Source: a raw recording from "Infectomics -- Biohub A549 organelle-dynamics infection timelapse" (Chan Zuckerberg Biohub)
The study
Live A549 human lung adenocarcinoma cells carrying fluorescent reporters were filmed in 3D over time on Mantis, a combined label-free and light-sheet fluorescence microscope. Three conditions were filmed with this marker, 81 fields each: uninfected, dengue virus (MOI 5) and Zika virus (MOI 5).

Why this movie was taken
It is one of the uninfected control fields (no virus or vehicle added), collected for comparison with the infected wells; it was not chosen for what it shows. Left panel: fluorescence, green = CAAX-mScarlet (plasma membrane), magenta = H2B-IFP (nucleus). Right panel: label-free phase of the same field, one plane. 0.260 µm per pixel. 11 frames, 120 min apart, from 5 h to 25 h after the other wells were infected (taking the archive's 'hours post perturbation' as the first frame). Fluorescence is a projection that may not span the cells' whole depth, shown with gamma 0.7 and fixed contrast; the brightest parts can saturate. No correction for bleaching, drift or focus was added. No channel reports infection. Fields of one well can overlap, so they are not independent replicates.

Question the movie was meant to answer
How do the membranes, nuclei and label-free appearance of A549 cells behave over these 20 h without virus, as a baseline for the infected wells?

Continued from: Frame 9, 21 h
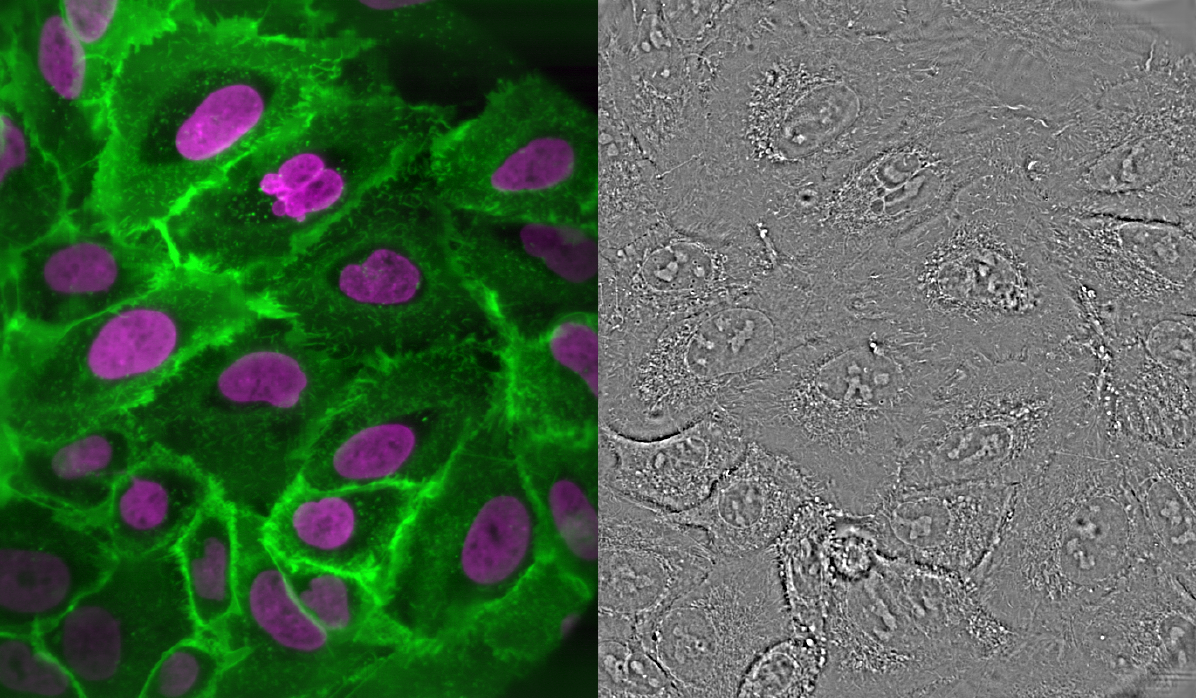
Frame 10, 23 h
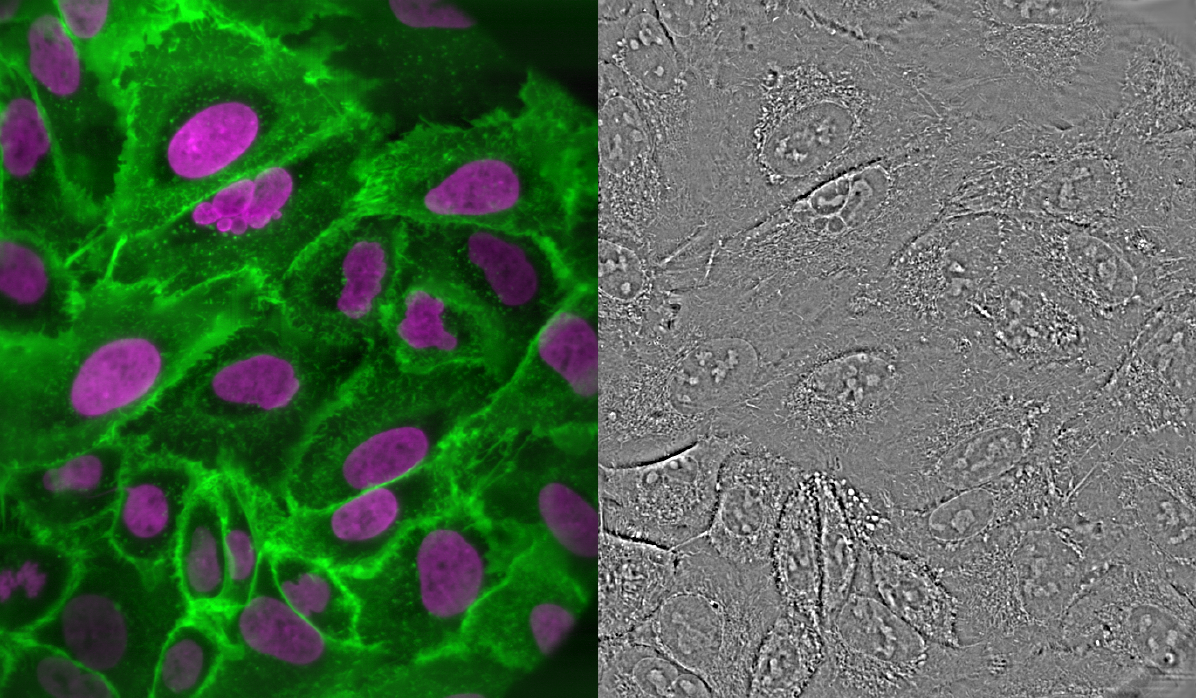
The cell with the heart-shaped nucleus has divided. Two smaller, lobed nuclei now lie where its single nucleus was, with CAAX-positive borders forming between them, so cytokinesis looks advanced or complete. Metaphase and anaphase fell between frames, but lumpy nuclei in partly spread sisters fit early G1, when envelopes have re-formed around chromatin that is still expanding. A nucleus splitting without mitosis is less likely given the membrane between them. Some irregular nuclei in this baseline are therefore just post-mitotic.

At the lower left edge, another cell is in mitosis. Its smooth, dim nucleus has become a rough mass of thick chromatin arms, about a third of its former area with peak H2B more than doubled, in a cell with an intact outline. This fits prometaphase much better than lobing or apoptotic fragmentation, which would leave smooth separate bodies.

In the bottom group, a slender cell with a smooth nucleus now stands where the refractile ring was, so the ring was most likely a rounded live cell. Four small cells now share this corner, the number two divisions should give.

The multilobed nucleus has fanned its lobes into a row with small round bodies alongside, while its cell narrows against the uppermost cell. It remains misshapen without collapsing.

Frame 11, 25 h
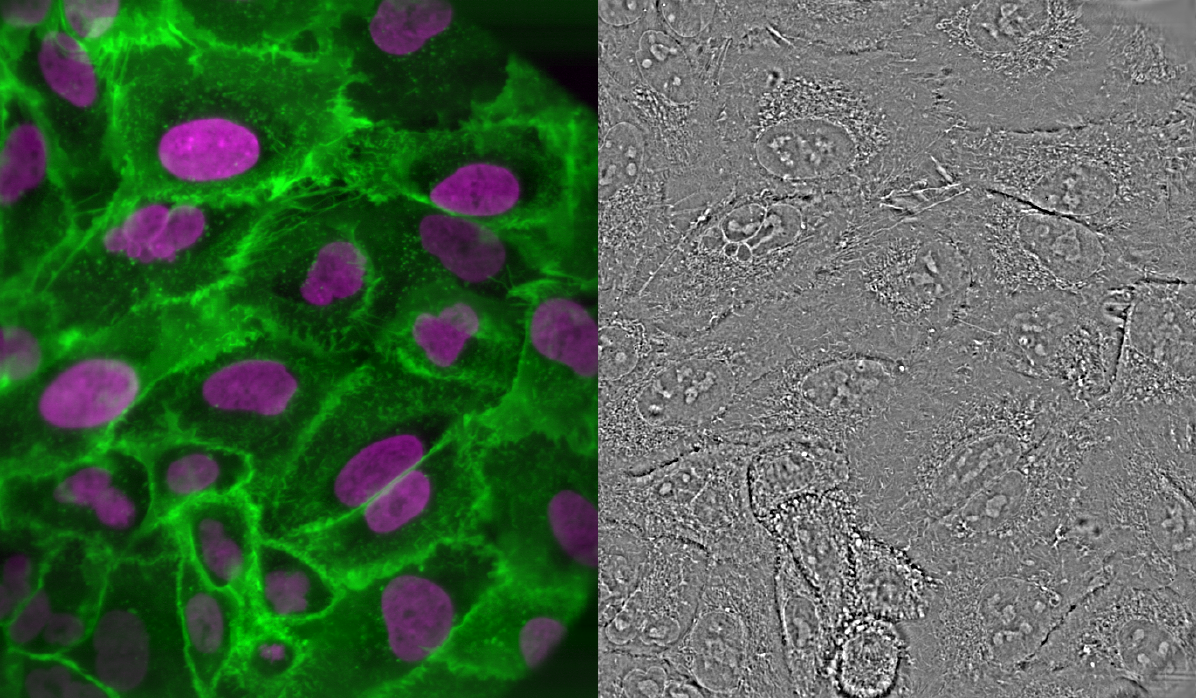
The sisters of the heart-shaped cell are behaving like new G1 cells: their nuclei have moved from about 20 to 33 µm apart and are larger and less lumpy, though still notched. This strengthens the division reading, with chromatin decondensing and nuclei expanding as each cell regains its own adhesions.

At the lower left edge, the prometaphase mass has given way to three small, smooth nuclei as dim as the mother's. Two share one CAAX outline with no membrane between them, and a third lies across a border. Mitosis therefore seems to have ended with one binucleate daughter, through a multipolar division or faulty segregation, although the frame cuts the group. This is one way misshapen, multipart nuclei can arise without virus.

In the bottom group, one cell has rounded into a refractile sphere 17–20 µm across where a broad oval nucleus lay nearby at 23 h. Only a small H2B patch is in view, but it is dense and clumped like mitotic chromosomes, so mitotic rounding is more likely than death or detachment; no later frame decides.

Two central neighbours press their nuclei closer against a thin, straight CAAX-positive border, probably a tight or slightly overlapping contact. The multilobed nucleus has drawn its lobes together again without collapsing. The uninfected baseline thus includes persistent motility, division, transient rounding and misshapen nuclei.

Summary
A549 cells balance protrusion, contraction and adhesion, and here they turned scattered cells into a continuous sheet while several divided. At 5 h they were sparse, with about 40% of the substrate bare and ruffles and filopodia or microvilli at their surfaces. From 7 to 11 h central cells spread, met and joined neighbours. Bare substrate fell to about 13% at 11 h, 4% at 13 h and almost none by 17 h, as one bright cell crawled toward the left-edge group, trailing membrane spikes that fit retraction fibres. By 21–25 h CAAX-mScarlet marked long, membrane-rich borders, yet cells still moved and changed neighbours. Actin, cadherins and Rac are unlabelled, so their roles are inferred from other epithelial cells.

Nuclei changed shape reversibly as cells spread and moved. Division became visible from 17 h: a prophase nucleus beside a blebbing rounded pair (17 h) was followed by small daughters that respread (19–23 h); the heart-shaped nucleus was replaced by two (23 h); and a prometaphase cell (23 h) was followed by three small nuclei, two in one cell (25 h). A cell rounded at 25 h with dense, clumped chromatin is probably mitotic too.

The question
Partly answered. Without virus, membranes shift from ruffled free margins (5–11 h) to extensive contacts (21–25 h), while surface protrusions thin and re-form. Most nuclei keep smooth chromatin and nucleoli, but notches, lobes, small chromatin bodies and, from 17 h, mitotic and lumpy post-mitotic nuclei also occur. In phase, many cells become flatter, while rounded, blebbing or refractile cells (17–21, 25 h) are mostly explained by division. None of these features alone should therefore be read as infection. H2B-IFP signal drops by about 30–45% between 5 and 7 h in this field, two other control fields and a dengue field alike, so that fall is probably an imaging effect such as bleaching. I saw no confirmed death. One field sampled every 2 h cannot give rates of division or death, follow a whole mitosis, or show what infection changes; that needs independent wells and matched infected fields.

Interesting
1. Multilobed nuclei persist, and one may have been seen to begin. The upper-right one regrouped its lobes from 15 to 25 h without collapsing, and the 23 h prometaphase apparently left a binucleate daughter. Failed or multipolar mitosis is a plausible source, a weak lamina another; persistence is fairly sure, cause unknown. A dengue field also has a multilobed nucleus at its first frame. Lamin and centrosome staining, DNA content and faster H2B imaging would test this.

2. Nuclear notches often face a puncta-rich perinuclear zone, and some form or open within 2 h (15–17 h). Centrosomal microtubules or packed organelles could press there; in HL-60 cells nuclear lobulation needs intact microtubules (PMC516025). The shape change is clear, the mechanism a guess. Labelling centrosomes, Golgi and tubulin, then briefly depolymerising microtubules or inhibiting myosin, would separate these.

3. Surface protrusions become dense as a cell contracts and sparse as it respreads (9–11 h), suggesting a membrane reserve. I am moderately sure of the pattern, less of the reserve, because projection depth could contribute. Full-depth surface area and volume measurements, with actin labelling and controlled spreading, would test it.

